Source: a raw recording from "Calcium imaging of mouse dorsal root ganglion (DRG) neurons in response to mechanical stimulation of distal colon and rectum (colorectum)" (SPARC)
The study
The authors keep mouse dorsal root ganglia connected to the distal colon and rectum in a warmed, superfused chamber. They stimulate the gut mechanically, then chemically, to characterize its sensory neurons and locate them in the ganglia. A saline and a zymosan group are recorded.

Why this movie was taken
It is one of many recordings in a collection surveying ganglia, and nobody chose it for what it shows. It films the L2 ganglion of a male mouse, 17.2 weeks, saline group. VGLUT2 sensory neurons express GCaMP6f, brighter when calcium rises; only a small share of a ganglion's neurons serve the colon. The stimulus, read from the file name, is probably graded distension (15 to 60 mmHg); onset times are not recorded. Top: widefield fluorescence, reduced in size. Bottom: the same field, aligned, showing each spot's rise over baseline relative to its surroundings (black none, white 4%), lightly smoothed. It hides changes shared by the whole field; focus shifts, movement or debris can light it up, and rings or crescents are probably dust. The 175 frames, one in 12 of 2100, cover about 35 s (timing inferred from other recordings), so brief events can be missed. Scale not recorded.

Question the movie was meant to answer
Do any cells in this ganglion change fluorescence during the recording, and if so where and when?

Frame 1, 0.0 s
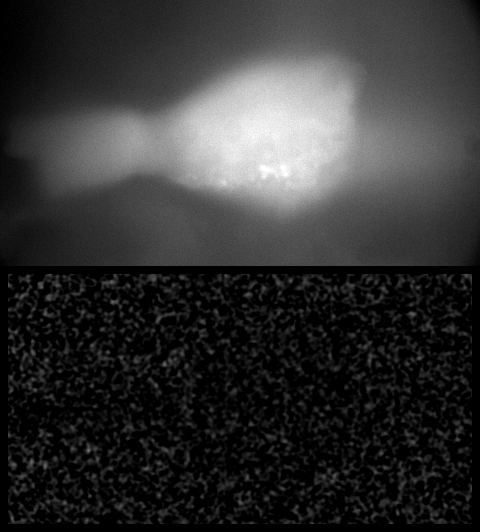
The L2 dorsal root ganglion is a swelling packed with sensory cell bodies, continuous here with a paler trunk on its narrow side, which is probably root or spinal nerve; the frame does not say which. Each neuron sends one axon branch to the periphery and one to the spinal cord. In the few that serve the colon, stretch of the gut wall opens mechanically gated channels at the endings, and spikes travel toward the cord, some invading the soma. There they open voltage-gated calcium channels, and the calcium that enters brightens GCaMP6f. Distension, if that is the stimulus, therefore asks which somata receive colonic spikes. One review places the somata of colonic splanchnic afferents in T10 to L1 ganglia (PMC6288476), so L2 is at the fringe and responders should be few.

At this moment no neuron shows a calcium rise: the relative-change map holds only fine noise across ganglion, trunk and empty surround alike. The ganglion's diffuse glow probably sums resting GCaMP from many overlapping, out-of-focus somata. A small cluster near one margin, with fainter spots along the same edge, stands out moderately, its cores a tenth or so brighter than the tissue beside them. These may be superficial neurons with high indicator expression or raised resting calcium, or autofluorescent material; brightness alone does not show that they are firing.

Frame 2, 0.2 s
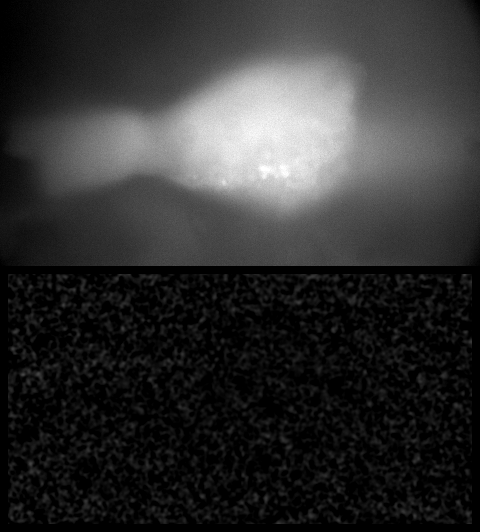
The ganglion stays quiet over these 0.2 s: no neuron shows a calcium rise that stands out from noise. The relative-change map is still fine speckle, weaker than at the very first frame and no stronger over the ganglion than over the trunk or the empty surround, with no patch the size and shape of a soma. The bright marginal cluster keeps its place and brightness within the noise, so it gives no sign of either firing or movement.

GCaMP6f generally rises within tens to hundreds of milliseconds, so a strong burst in a superficial soma could already have begun to show. Its absence suggests that gut afferents with visible somata here are not firing vigorously, perhaps because distension has not started or is below their threshold. Single spikes, or activity in deep neurons diluted by out-of-focus glow, could still go undetected.

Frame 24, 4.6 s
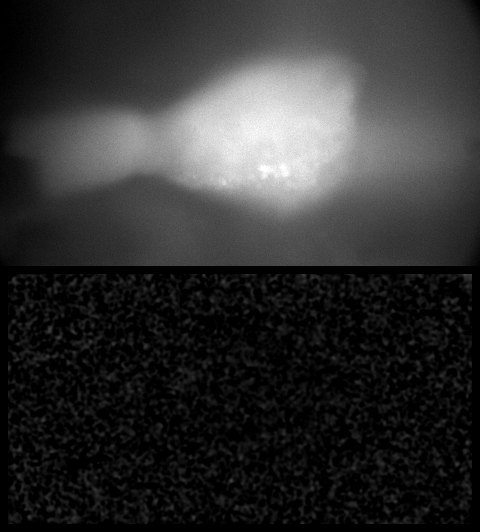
The ganglion stays quiet for another 4.4 s, with no soma showing a calcium rise above the noise. The relative-change map remains fine speckle, no stronger over the neurons than over the empty surround. A faint unevenness over the trunk near 1 s does not persist and has no cell-like shape, so it is not evidence of axonal activity.

This longer silence says more than the first 0.2 s did. Repetitive firing should make somatic calcium build up, because each spike adds calcium before the last has cleared, so a sustained distension response in a superficial neuron would probably have emerged by now. Either the gut is still at rest or the pressure is too low to recruit colonic neurons visible here. The marginal cluster stays bright without a matching rise, which favours high indicator expression or autofluorescence over fluctuating firing, although steadily raised calcium would be absorbed into the baseline.

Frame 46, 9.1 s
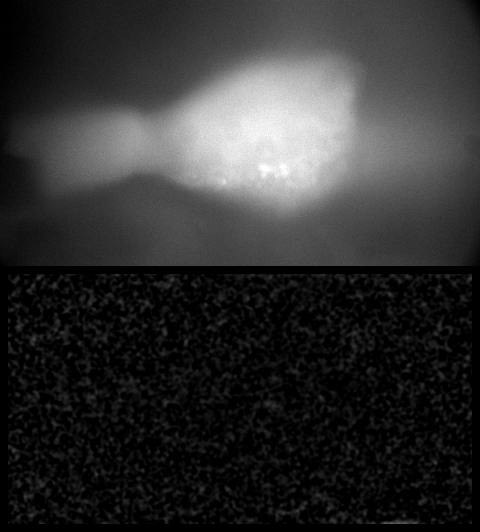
One soma-sized patch near the middle of the ganglion steps up weakly and stays up, so it may be a neuron whose calcium has risen. It is absent at 4.6 s, appears by about 4.8 s in one or two sampled frames, and then holds a plateau near 0.9% above its surroundings to 9.1 s. The patch lies a short way inward from the bright marginal cluster. GCaMP6f loses its signal within a fraction of a second to a second, so a plateau of over 4 s would need calcium to keep entering, as in steady low-rate firing in a deep soma diluted by its neighbours' glow.

The onset coincides with a small displacement of the tissue, by far less than a soma's width, which also lights a streak at the field's edge where there are no neurons. The patch also touches the rim of a dark disc that is probably dust, so an optical origin is a serious alternative. A pull on the attached nerve as the gut is stretched could link the movement and the rise, but that is a guess. No soma shows the large rise expected from vigorous firing.

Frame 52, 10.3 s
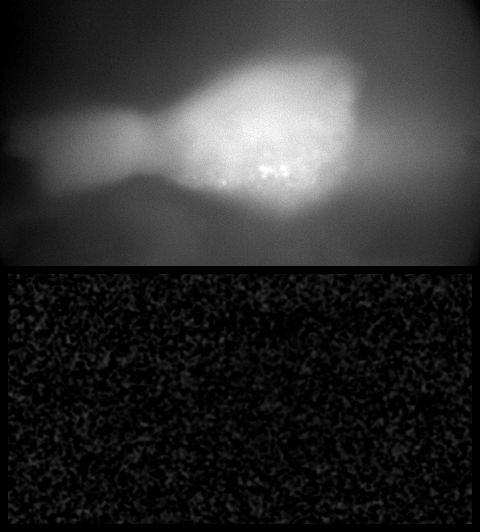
The mid-ganglion patch persists while the tissue returns toward its earlier position, which favours a local change in one cell a little over simple movement. The patch is slightly weaker by 9.9 to 10.3 s but still distinct from the speckle on average, whereas the streak at the field's edge drops almost to nothing at about 9.8 s. If displacement alone had made the patch, the two should have gone together.

A neuron firing at a low, steady rate would keep a small elevated calcium level like this, with each spike's entry balancing what pumps and buffers remove. The nearby optical blemish keeps this uncertain. The displacement lasted about 5 s, the length of one pressure step in an earlier study by this method (PMC6513768), so a distension step is possible, but nothing in the movie records pressure. No other soma shows calcium building up.

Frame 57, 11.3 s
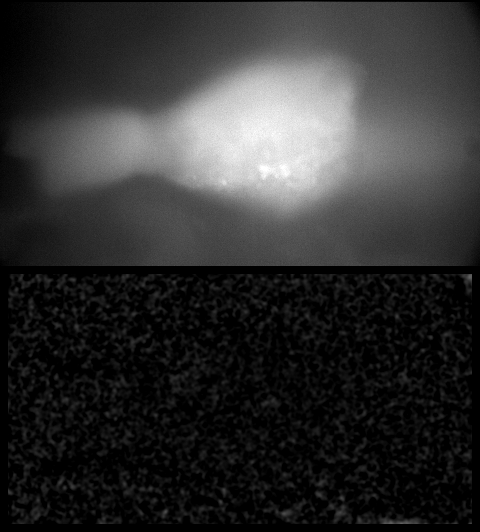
The mid-ganglion patch continues as a flat, weak elevation, so if it is a neuron it is neither adding calcium nor clearing it. It stays close to 0.8% above its surroundings from 10.3 to 11.3 s, in the same place inward from the marginal cluster. A deep soma firing steadily at a low rate could sit at such a level, with entry and removal in balance.

Movement is tested directly here. At 11.3 s the tissue jumps briefly and the streak and corner at the field's edge light up, but the patch does not change with the jump. A spot produced by the tissue sliding past a blemish should have responded, so simple displacement becomes a weaker explanation. A slower change in focus could still contribute. Gut contraction, distension or superfusion flow could have caused the jump; the movie does not say which. The marginal cells stay bright without a matching rise, and no other neuron is recruited.

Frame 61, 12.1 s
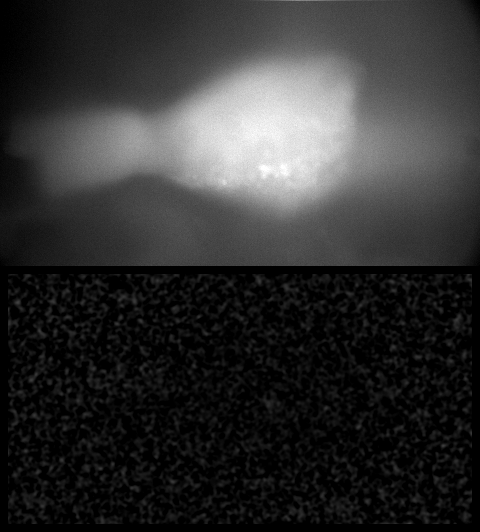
The mid-ganglion patch still holds its weak elevation, and no second neuron joins it during these 0.8 s. It dips a little at 11.5 and 11.7 s and is back at its earlier level by 11.9 to 12.1 s, variation no larger than frame-to-frame noise. It has now lasted about 7 s, which is too long for one short burst read out by GCaMP6f and would need repeated spikes or another lasting source of calcium.

The signals at the field's edge and corner, away from the neurons, have largely faded by 12.1 s as the tissue settles, while the patch remains. That again separates it from displacement, although a slow focus change beside a blemish is not excluded. The marginal cells show no rise, and nothing identifies the patch as a colonic afferent driven by distension.

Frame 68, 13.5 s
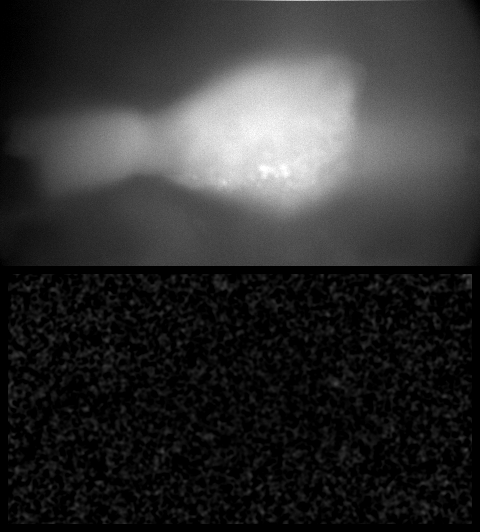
A second cell switches on just inside the ganglion's broad end, with the clearest calcium-like rise so far. Its small spot is absent at 12.1 s, begins to brighten at about 12.3 to 12.5 s, and within roughly half a second is close to the level it holds to 13.5 s, about 1.5% above its surroundings. GCaMP6f would rise like this if a soma went from silence to repeated spikes. The spot is only about half as wide as the mid-ganglion patch, so it may be a small neuron or the sharpest part of a blurred one.

No neighbouring texture changes with it, and the tissue barely moves, so displacement is a poor explanation; a bright particle settling there remains possible. The mid-ganglion patch fades over the same second and is near the noise by 13.5 s. That may be coincidence, or different afferents stopping and starting as conditions in the gut change, which is a guess. The marginal cells show no rise.

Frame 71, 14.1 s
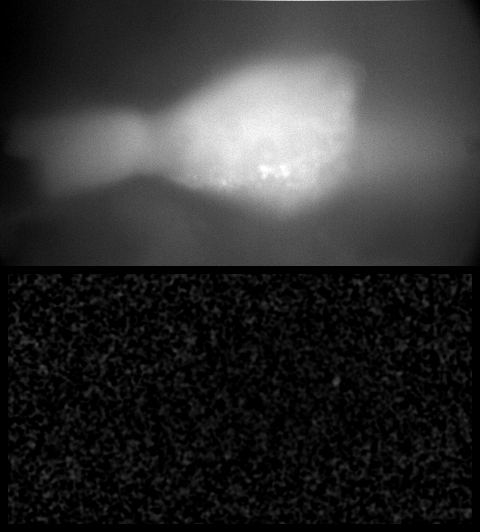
The cell just inside the ganglion's broad end keeps its calcium-like signal at a plateau. Its compact spot is present at every sampled time from 13.5 to 14.1 s at about the same strength, so the rise finished quickly and is now being held. Because GCaMP6f and the soma's pumps would remove the calcium of one burst within about a second, a level held this long fits repeated spikes whose calcium entry balances its removal. Spikes faster than a few per second would merge into such a plateau; slower ones are also blurred here by the sparse sampling.

The corner signal away from the neurons weakens while the spot does not, and the surrounding border shows no matching change, so movement and refocusing explain it poorly. The mid-ganglion patch is now at noise level and the marginal cells are unchanged. Sparse recruitment of a colonic afferent is possible, but a link to distension is a guess.

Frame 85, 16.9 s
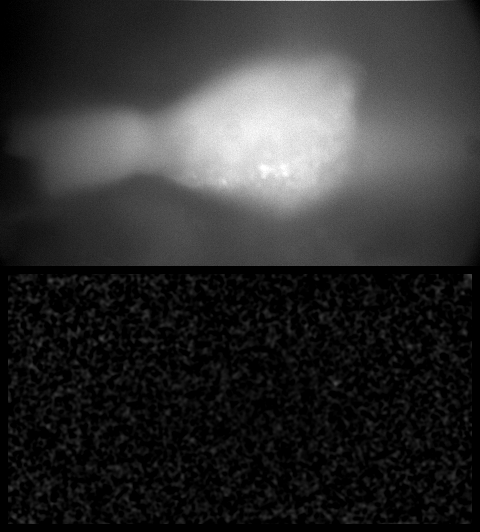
The cell at the ganglion's broad end stays active throughout these 2.8 s, with one partial dip. Its spot weakens to about half near 15.1 to 15.5 s, recovers by about 16 s and is still clear at 16.9 s. Averaged over the interval it is as strong as just after onset, about 1.5 to 2% above its surroundings. A neuron firing at an uneven rate would do this: calcium falls when spikes thin out and recovers when they resume, without returning to rest.

The signal has now lasted over 4 s. That is about the length of a pressure step used in an earlier study (PMC6513768), but with no onset times the two cannot be matched, and a neuron with ongoing activity of its own would look the same. The field corner flickers without following the spot, which argues against a shared optical cause. No other soma, including the mid-ganglion candidate, shows a rise.

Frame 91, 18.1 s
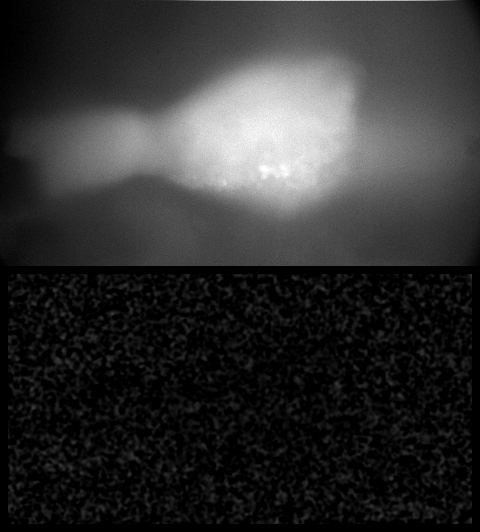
The cell at the ganglion's broad end keeps its signal and strengthens slightly. Its spot is present throughout, is clearest at about 17.5 to 17.7 s, and at 18.1 s is still as strong as at 16.9 s. These ups and downs ride on a plateau that has not returned to rest since about 12.5 s. In a neuron, that would mean calcium keeps entering for over 5 s, with modest changes in firing rate rather than separate bursts.

The field corner dims over this interval while the spot holds, so the two do not move together. The tissue also shifts slightly at about 17.7 s without removing the spot. A persistent focus change confined to one place, or a settled bright particle, is harder to rule out than movement. The marginal cells and the mid-ganglion candidate show no convincing rise, so at most one cell is active, and whether it serves the colon is unknown.

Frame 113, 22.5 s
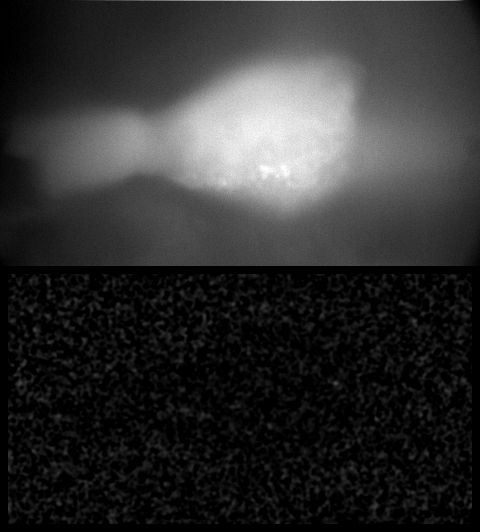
The cell at the ganglion's broad end holds its plateau for another 4.4 s. Its compact spot stays in place throughout, a little weaker at 20.3 s and strongest at 21.1 s, with an average close to that of the seconds before. Since it rose at about 12.5 s it has kept most of its signal for 10 s. Repeated spikes with each calcium load overlapping the next could hold a soma at this level; so could a slower calcium leak in a stressed cell. It neither climbs nor adapts visibly, which is not what a brief pressure step would be expected to produce.

The corner away from the neurons is not bright at 21.1 s, when the spot is clearest, so a field-wide shift does not explain it. Slower bleaching than its surroundings cannot explain it either, because the rise took only about half a second. The mid-ganglion candidate, marginal cells and trunk show nothing above the speckle.

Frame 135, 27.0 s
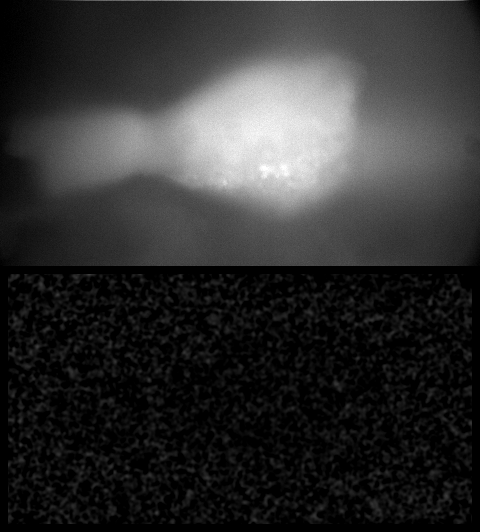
The cell at the ganglion's broad end remains elevated, and the mid-ganglion candidate may be starting to return. The broad-end spot dips at about 24.7 s, recovers by 25.5 s and is still present at 27.0 s, averaging about 1.6% above its surroundings. After more than 14 s this is a lasting change of state, not a series of separate flickers. A neuron firing tonically could hold it, as could a lasting calcium leak; a colonic afferent following brief pressure steps would more likely rise and fall with them.

The mid-ganglion patch, at noise level since about 14 s, lifts weakly from about 25.7 s, reaches the limit of detection near 26.5 s and falls back a little by 27.0 s. It is too faint to call a response. The marginal cells show neither a calcium rise nor clear refocusing, and the trunk stays at noise level.

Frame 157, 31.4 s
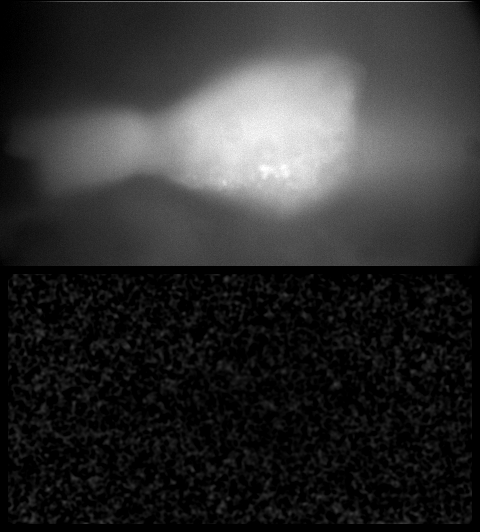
A third soma-sized spot gives the recording's clearest brief rise and fall. It lies between the mid-ganglion candidate and the broad end, starts to brighten by about 28.0 s, peaks near 0.9 to 1.2% above its surroundings at 28.8 to 29.2 s, and is mostly gone by 30.2 s. A soma that fires a short train would admit calcium and then clear it over about this time. The spot is round and as wide as a soma elsewhere in this ganglion, and in another recording of the same ganglion, with flow along the gut lining, a spot overlapping this place rises strongly for several seconds. It is therefore probably a neuron, though whether it serves the colon is not shown.

The broad-end cell stays elevated throughout. The mid-ganglion patch returns as the third spot fades, reaching its earlier level by about 29.6 to 30.6 s and still visible more weakly at 31.4 s. The tissue shifts slightly near 30.2 s, so its return is less certain than the third cell's transient. The marginal cells and trunk show no sustained rise.

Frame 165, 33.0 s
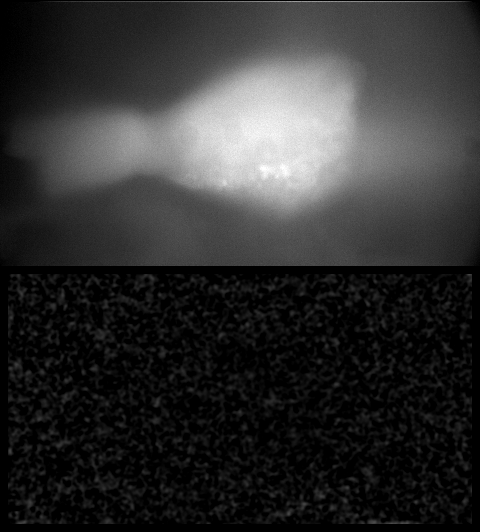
Two places in the ganglion stay weakly elevated for another 1.6 s, and the third cell's brief transient does not repeat. The broad-end cell holds its signal, a little lower by 32.8 to 33.0 s but not lost. The mid-ganglion patch also persists, at about the level of its first episode. If both are neurons, calcium is entering each about as fast as pumps and buffers remove it; neither is building up.

The mid-ganglion patch needs more caution now, because the tissue has begun to shift again and faint crescents form around optical blemishes elsewhere. The speckle is, if anything, weaker over the bright ganglion than over the dim surround, as expected where more light gives a steadier measurement. A sustained rise of a few percent in a superficial soma should therefore have stood out, so any recruitment is sparse and weak. The marginal cells and trunk show no rise, and the recording cannot tell whether pressure was being applied.

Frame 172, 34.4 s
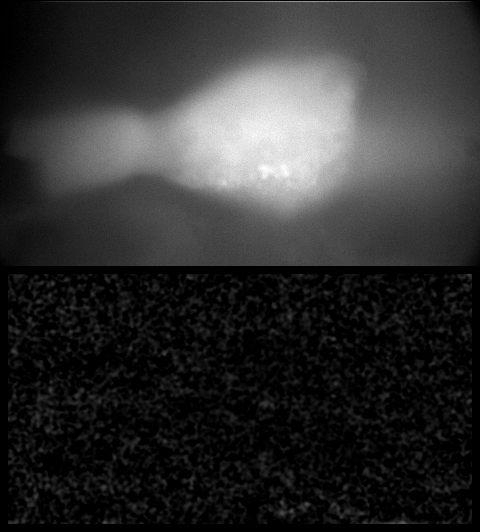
The ganglion nears the end of the recording with its broad-end cell still above its starting level. The spot is weaker than in its first seconds and dips at 34.2 s, but on average it remains over 1% above its surroundings, some 22 s after it appeared. The mid-ganglion patch is also present and strengthens again at about 33.6 to 33.8 s. Its strengthening accompanies a growing displacement of the tissue and a bright streak at the field's edge, so part of it may be optical.

The trunk's far end looks slightly uneven by 34.2 to 34.4 s, but equally faint smudges lie off the ganglion where there are no somata, so the shift explains it better than spikes in axons. The slow decline of the broad-end signal could be falling firing, bleaching or both. A rise held this long does not resemble the response to one brief pressure step, and nothing shows whether the gut was distended.

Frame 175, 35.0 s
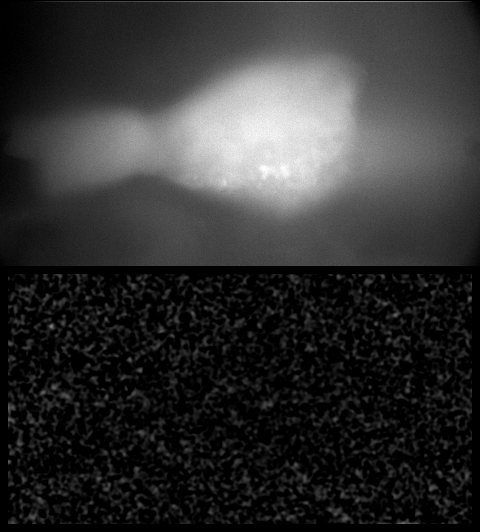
The recording ends with the broad-end cell and the mid-ganglion patch both still elevated. The mid-ganglion patch is at its strongest at 34.8 to 35.0 s, about 0.9% above its surroundings. A deep soma firing at a low rate could do this, but the tissue is displaced and the patch touches an optical blemish, so this last strengthening is not good evidence of firing. The marginal somata beside it do not look sharper; their contrast has slowly fallen through the recording, as bleaching or a slight loss of focus would cause.

The broad-end spot is visible at 34.6 and 34.8 s and less certain at 35.0 s, when speckle strengthens everywhere, including off the tissue. That is noise, perhaps from less smoothing at the last frame, so neither the spot's weakening nor the grains over the trunk should be read as calcium. The marginal cells show no rise.

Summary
The L2 ganglion houses sensory somata whose peripheral axons reach targets including, for a few, the colon. When gut stretch excites those endings, spikes travelling toward the cord can invade the soma and open voltage-gated calcium channels, and GCaMP6f brightens. Pumps and buffers then clear the calcium, so a brief train gives a rise and fall, and steady firing can hold a plateau.

Most of the ganglion stayed quiet for 35 s, but three small places changed. A spot just inside the broad end was absent until about 12.3 s, rose within roughly half a second to about 1.5% above its surroundings, and stayed elevated with partial dips to the end. A soma-sized patch near the middle stepped up by about 0.9% at 4.8 s, held until about 12.5 s, faded by 14 s, and returned from about 29 s to the end after a faint lift near 26 s. A third soma-sized spot between them rose from about 28.0 s, peaked near 29 s at about 1%, and was mostly gone by 30.2 s. Bright marginal somata and the trunk showed no sustained change.

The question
Yes, cells probably changed, weakly and in few places. The broad-end spot is the strongest case: absent at 10.3 s, compact at 14.1 s and still present at 31.4 s, with no matching change in nearby texture and no dependence on tissue movement. The third spot, at 29.0 s, has the shape of a calcium transient and overlaps a spot that rises strongly in another recording of the same ganglion. The mid-ganglion patch is less certain, because it touches an optical blemish and both episodes overlap tissue displacement; yet it did not jump when the tissue did at 11.3 s. None reaches the 3% rise within 200 ms that an earlier study by this method required (PMC6513768), although blur and sparse sampling would shrink a real response. Without onset times, no change can be tied to distension. The movie cannot exclude single spikes, deep neurons, activity between sampled frames, or a change shared by the whole field.

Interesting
First, the broad-end spot switches on and stays on for some 22 s. The lasting rise is certain; that it is a neuron's calcium is likely, and tonic firing is only one cause. A calcium leak in a stressed cell or a settled bright particle could look similar. Earlier work by this method used 5 s pressure steps (PMC6513768), which a 22 s plateau does not obviously follow. In another recording of this ganglion a spot at the same place starts raised and falls over several seconds, which favours a cell over debris. Full-rate traces, and blocking spikes with tetrodotoxin, would help, though some visceral afferents use resistant sodium channels.

Second, the third cell may answer more than one gut stimulus. A spot overlapping it rises strongly when fluid flows along the gut lining, and here it gives a short transient in a recording probably made during distension. A neuron driven by both would fit the muscular-mucosal class of that study, but one spontaneous burst would look the same. Confidence is moderate that it is the same neuron and low for its class. Repeating both stimuli with recorded onset times would test it.

Third, the tissue moved from about 4.8 to 9.8 s, close to the length of one 5 s step, and the mid-ganglion patch began with it. The attached gut may tug the ganglion as it is distended or contracts. Confidence is high for movement, low for its source. Recording gut pressure while imaging a calcium-insensitive fluorophore, with and without relaxing the muscle, would separate pull from firing.

